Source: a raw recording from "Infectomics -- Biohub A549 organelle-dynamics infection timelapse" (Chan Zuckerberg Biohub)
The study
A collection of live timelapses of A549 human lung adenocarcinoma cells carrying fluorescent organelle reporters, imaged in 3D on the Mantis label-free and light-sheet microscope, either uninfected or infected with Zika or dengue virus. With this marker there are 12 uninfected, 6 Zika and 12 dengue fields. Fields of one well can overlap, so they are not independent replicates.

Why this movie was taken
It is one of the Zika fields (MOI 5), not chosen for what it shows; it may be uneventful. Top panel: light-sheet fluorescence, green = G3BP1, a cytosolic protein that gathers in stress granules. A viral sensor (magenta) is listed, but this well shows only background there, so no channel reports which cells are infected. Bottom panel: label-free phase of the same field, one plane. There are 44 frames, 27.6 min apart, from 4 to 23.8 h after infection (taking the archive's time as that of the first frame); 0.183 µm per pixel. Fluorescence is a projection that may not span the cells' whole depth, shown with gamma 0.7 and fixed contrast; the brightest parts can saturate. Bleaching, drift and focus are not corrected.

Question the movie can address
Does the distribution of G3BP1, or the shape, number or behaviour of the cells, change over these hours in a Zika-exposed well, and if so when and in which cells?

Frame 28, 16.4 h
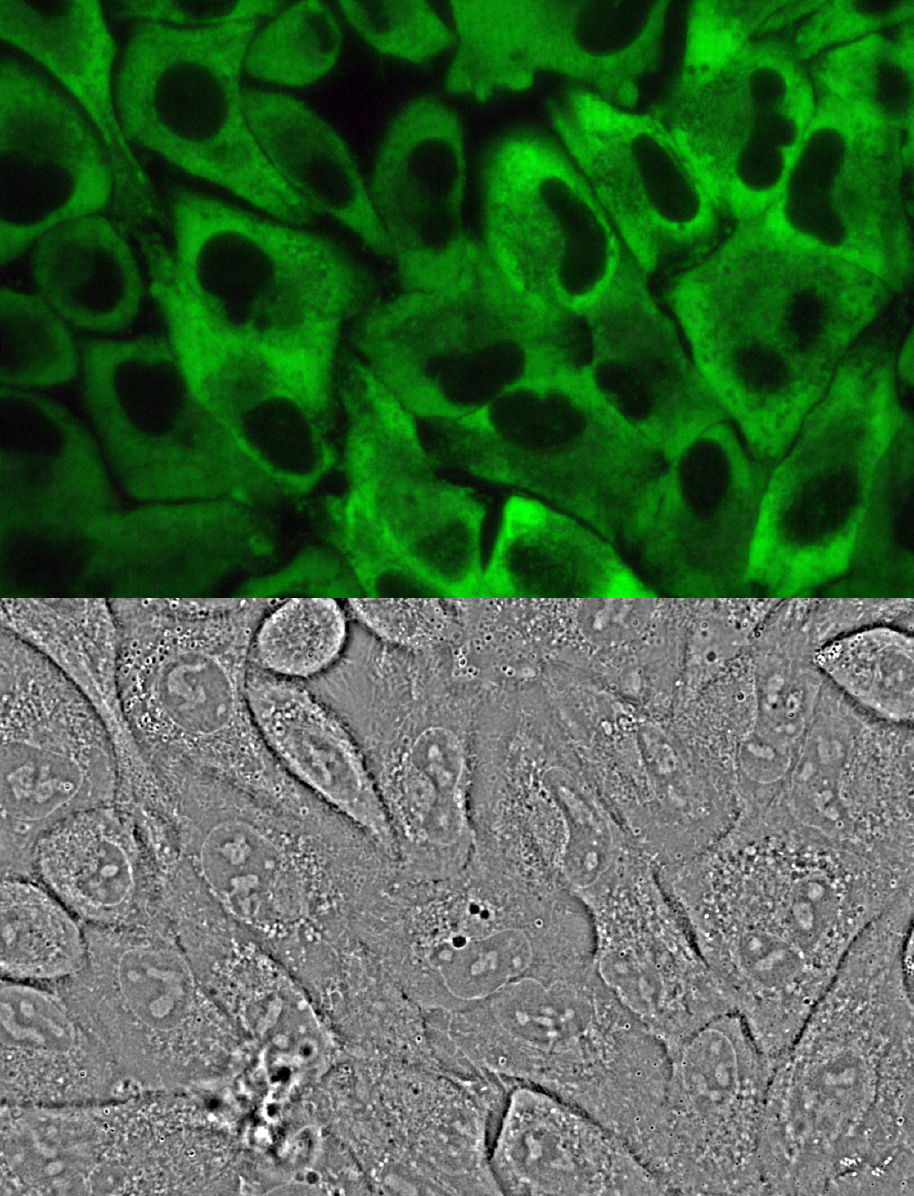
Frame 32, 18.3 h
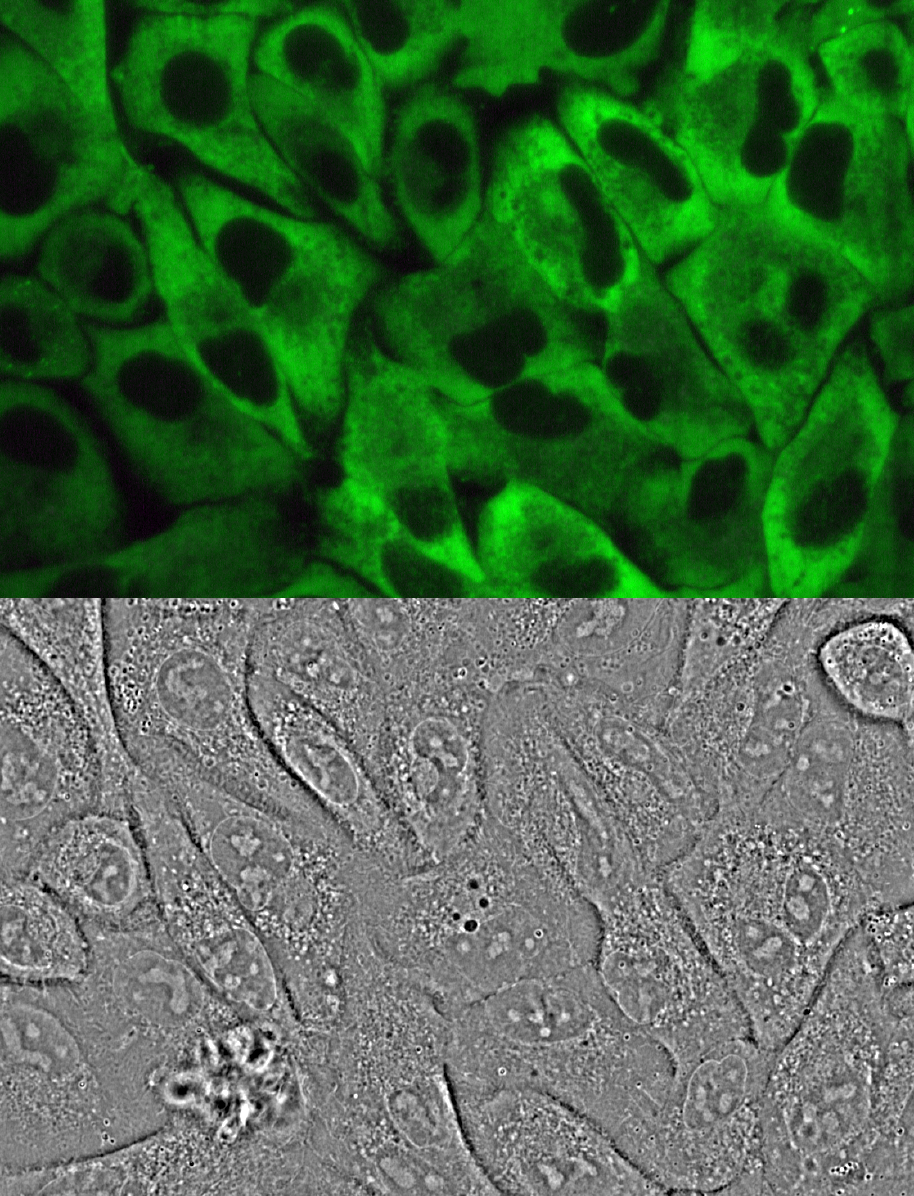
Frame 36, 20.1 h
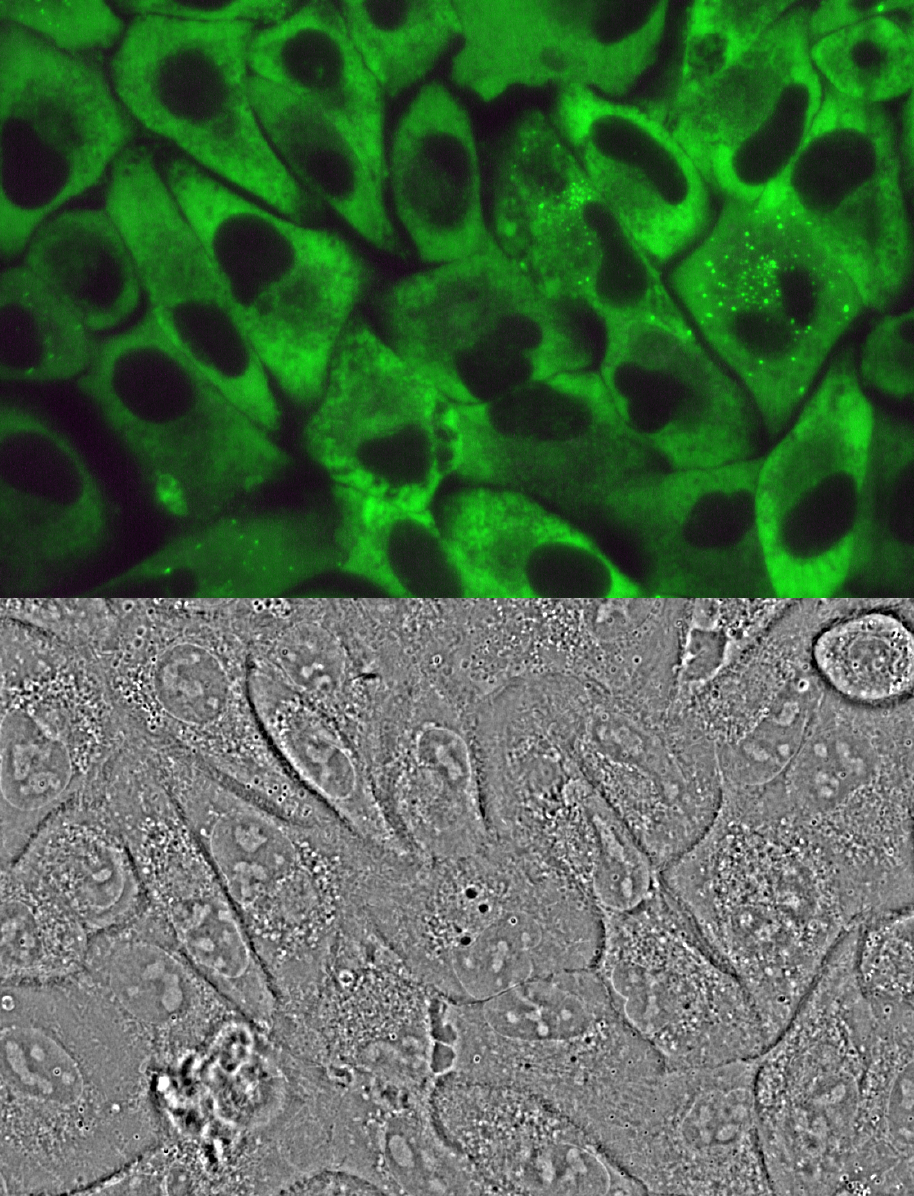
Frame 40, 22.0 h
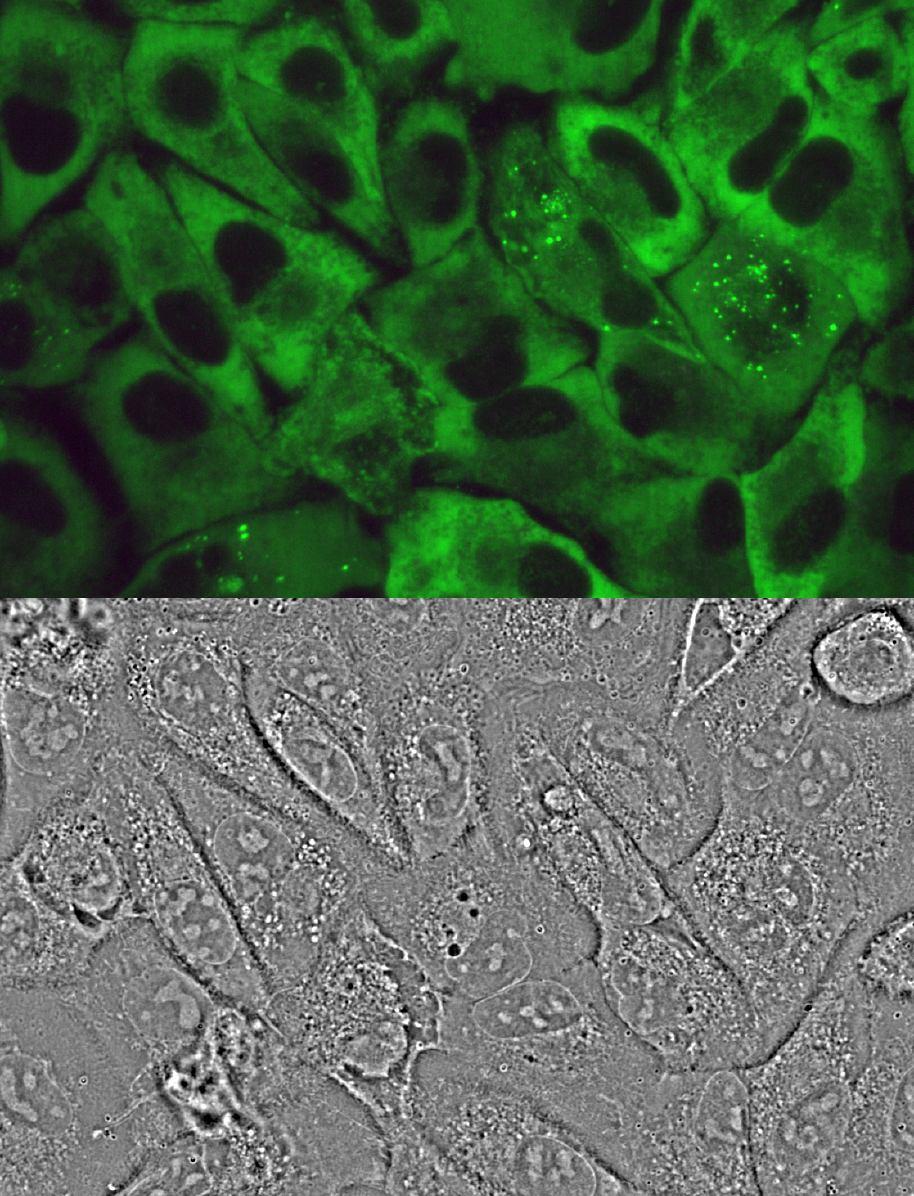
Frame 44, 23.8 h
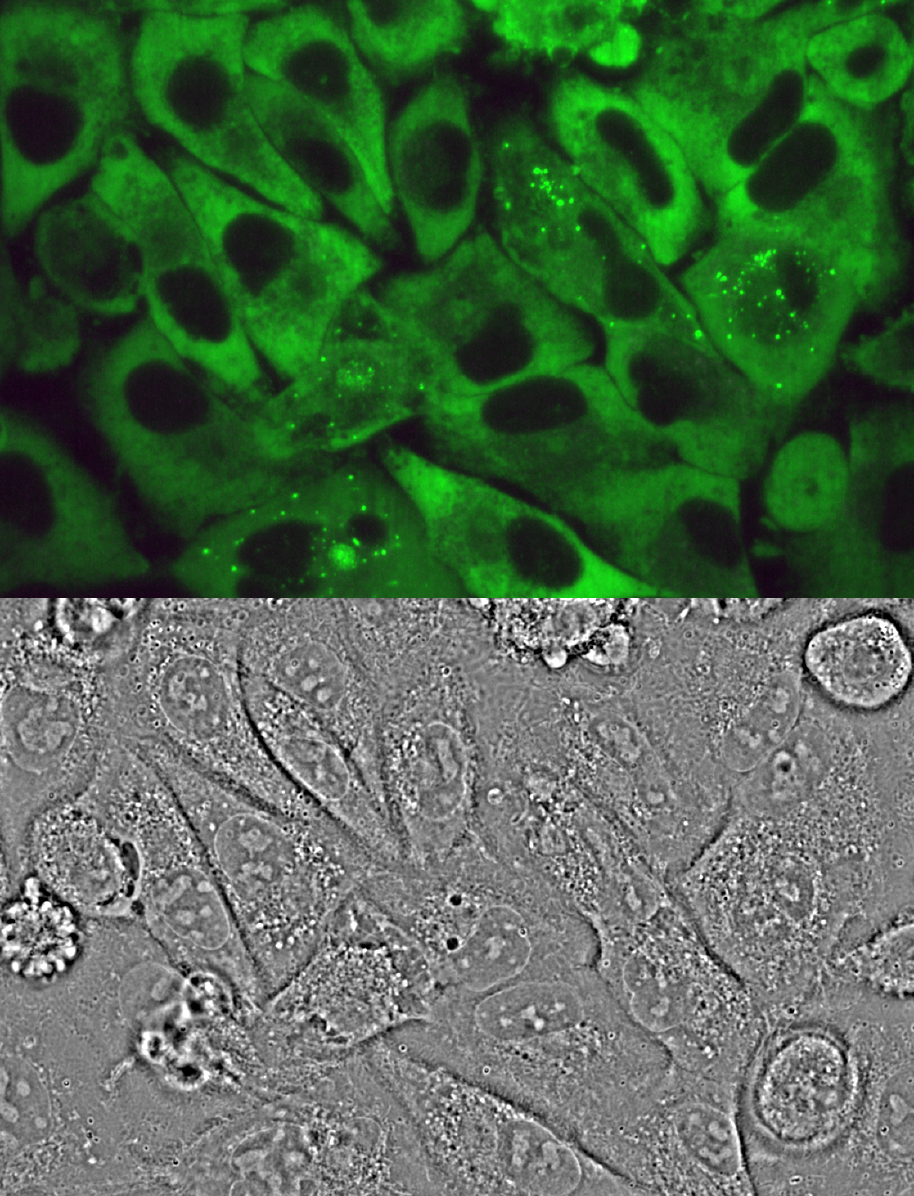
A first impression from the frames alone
Two routes to G3BP1 foci: G3BP1-poor gaps open first in two cells, while the binucleate cell forms foci directly. Frames: the left daughter opens large irregular G3BP1-poor areas at 19.2-19.7 h and has clustered foci by 20.1 h. The cell beside the remains opens a row of G3BP1-free spaces along one edge at 20.1-21.5 h and has many small foci by 22.4 h. The binucleate cell goes from smooth to many scattered foci without such gaps. The repeat in a second cell makes the order more than a one-cell curiosity. Knowledge: ER-derived vacuoles are known in Zika-infected cells, and eIF2α phosphorylation drives granule assembly. Inference: one class of cell may pass through membrane or edge remodelling before condensation, perhaps an ER-stress route as opposed to a PKR route. Brief retraction and thinning could look the same.

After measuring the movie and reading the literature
Vacuoles and G3BP1 dots appear in varying order
In one well of Zika-exposed lung cells, three of five closely followed cells opened clear internal vacuoles before gathering the protein G3BP1 into dots, but one did both within half an hour and one did the reverse, so a fixed order is not shown.

Late in this Zika-exposed well some cells develop clear compartments that exclude G3BP1, and some gather G3BP1 into bright foci. The first reader proposed two routes to foci, one through gaps and one direct.

What the claim needs first: a blind census, infection and ER markers, and a PERK/PKR readout. None was available. The order test that could be run is weak: of five cells showing both events, three are gap-first, one is within a frame and one is reversed. Three of four without the tie is no better than chance (sign test 0.31).

The description itself holds in 3 of 3 named cells. In the left daughter gaps are clear at 19.2-19.7 h, and strong foci jump from 3 to 17 at 20.1 h. Weak puncta rise during the same frames, and unexplained dark components occur earlier, at f27-28. In the cell beside the remains compartments open at 19.7-20.1 h and strong foci reach 10 at 21.5 h. The binucleate cell goes from 3 to 49 strong foci over 18.3-19.7 h with no visible vacuole. Phase shows the gaps as smooth, bright-rimmed compartments inside the cell, so projection alone did not make them; but a partial projection and one phase plane could shift apparent onsets by some frames.

In other fields of the well, one cell opens vacuoles at about 18.7 h and gains foci about 3 h later, which supports gap-first. Another has foci from about 16.4-16.9 h and a phase-visible vacuole only from about 19 h; its neighbour shows both within a frame. I also saw foci-only cells and three vacuole-only cells, one of them in dengue. The single uninfected field has neither, though the automated counter has a background there (up to 61 early).

The best account is two late events that share a time window without a fixed order in the cells examined. A causal link is untested. Diffuse G3BP1 falls 31% in the left daughter, but another gap-first cell gains foci with no loss, and the left daughter's sister dips 39% and recovers without foci, which speaks against simple dilution. Infection of individual cells, ER origin and stress-granule identity are inferred; small G3BP1 foci in A549 can be RNase L-dependent bodies.

No paper comes with the record. The nearest opened paper, PMC6971992, reviews Zika vacuolation, including Monel 2017, and granule inhibition separately; PMC7508361 shows vacuolation in myoblasts, and PMC6613768 altered granules. What remains new is timing both in single living cells, in five cells of one well. My searches covered open abstracts only.

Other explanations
1. Two true routes (ER-stress/PERK with vacuoles first; PKR without). For: 3 of 5 cells gap-first; C has no visible gaps. Against: F reversed, G within a frame, 3 vacuole-only cells; no pathway readout. About 0.15.
2. Vacuolation itself triggers foci, by dilution, loss of soluble G3BP1 or osmotic stress. For: A loses 31% of diffuse signal f33-44 and B 38% (450 to 281); foci in A rise in the step after large gaps open. Against: E shows no loss (190 to 201) yet gains foci; D dips 39% without foci; F is foci-first; foci occur without gaps. About 0.10.
3. Retraction, thinning or space between cells. Against: closed compartments in phase with G3BP1-bright cytoplasm outside. About 0.05.
4. Projection, focus or display artefact. The gaps cannot come from projection alone, because phase, a separate single plane, shows them, and neighbours in the same frames stay smooth. But a projection that does not span the cell could hide early foci or gaps and shift the apparent order by frames. About 0.05 for the order as a whole.
5. Identity of foci (separate from order): RNase L-dependent bodies are also small G3BP1 foci in A549 (PMC7008361). Cannot be told here.

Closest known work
Nearest opened: PMC6971992 (passages; review). It summarises Monel et al. 2017 (EMBO J; not opened): time-lapse and EM of ER-derived vacuoles and paraptosis-like death in Zika-infected cells; and separately says Zika inhibits stress-granule formation. Same: large vacuoles. Left as new: the relative timing of vacuoles and G3BP1 foci within single living cells, in five cells.
- PMC7508361 (opened, passages): Zika-infected myoblasts, caspase-independent vacuolation by EM; no G3BP1 in the passages read.
- PMC6613768 (opened, passages plus abstract): Zika disrupts arsenite-induced granules and redistributes granule proteins, by immunofluorescence; no vacuoles found.
- PMC7008361 (opened, passages): RNase L-dependent bodies, small G3BP1 foci in A549 after poly(I:C), independent of PKR; live imaging, not Zika vacuoles.
- PMC9640912 (opened, passages): live ER reporter in dengue; no match for granules or vacuoles in its main text.
- PMC7307175 (opened; search words gave no match; abstract read): RNase L products induce antiviral stress granules.
- PMC11234502, PMC13426940, PMC10754076: abstracts only; antiviral condensates, granule types by dsRNA sensor, live flavivirus ER clustering.

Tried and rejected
- Retraction or intercellular space: rejected by phase.
- Steady bleaching as the cause of A's loss: rejected, as D ends where it began. Thickness or focus changes are not rejected: D dips 39% and recovers.
- Dilution as a general cause: E gains foci without diffuse loss.
- Fixed gap-then-foci order: contradicted by F, not supported by G.
- Cells counted twice across fields: template matches up to 0.67 across fields against 0.60-0.75 for the same cell one frame later. The ranges overlap, so this is weak. A, C and F (0.41-0.51 across fields) are clearly distinct; B, E and G rest on appearance.
- Whole-field foci counts: uninfected field 12-29 from f24 on, but 61 at f1 and 40 at f14, so the counter has a background; at f44 main 139, other Zika 97-177, dengue 151, including debris from dying cells.
- First per-cell measurement returned nothing; rerun on crops. Total dark area includes the nucleus, so gap timing uses separate components plus phase.

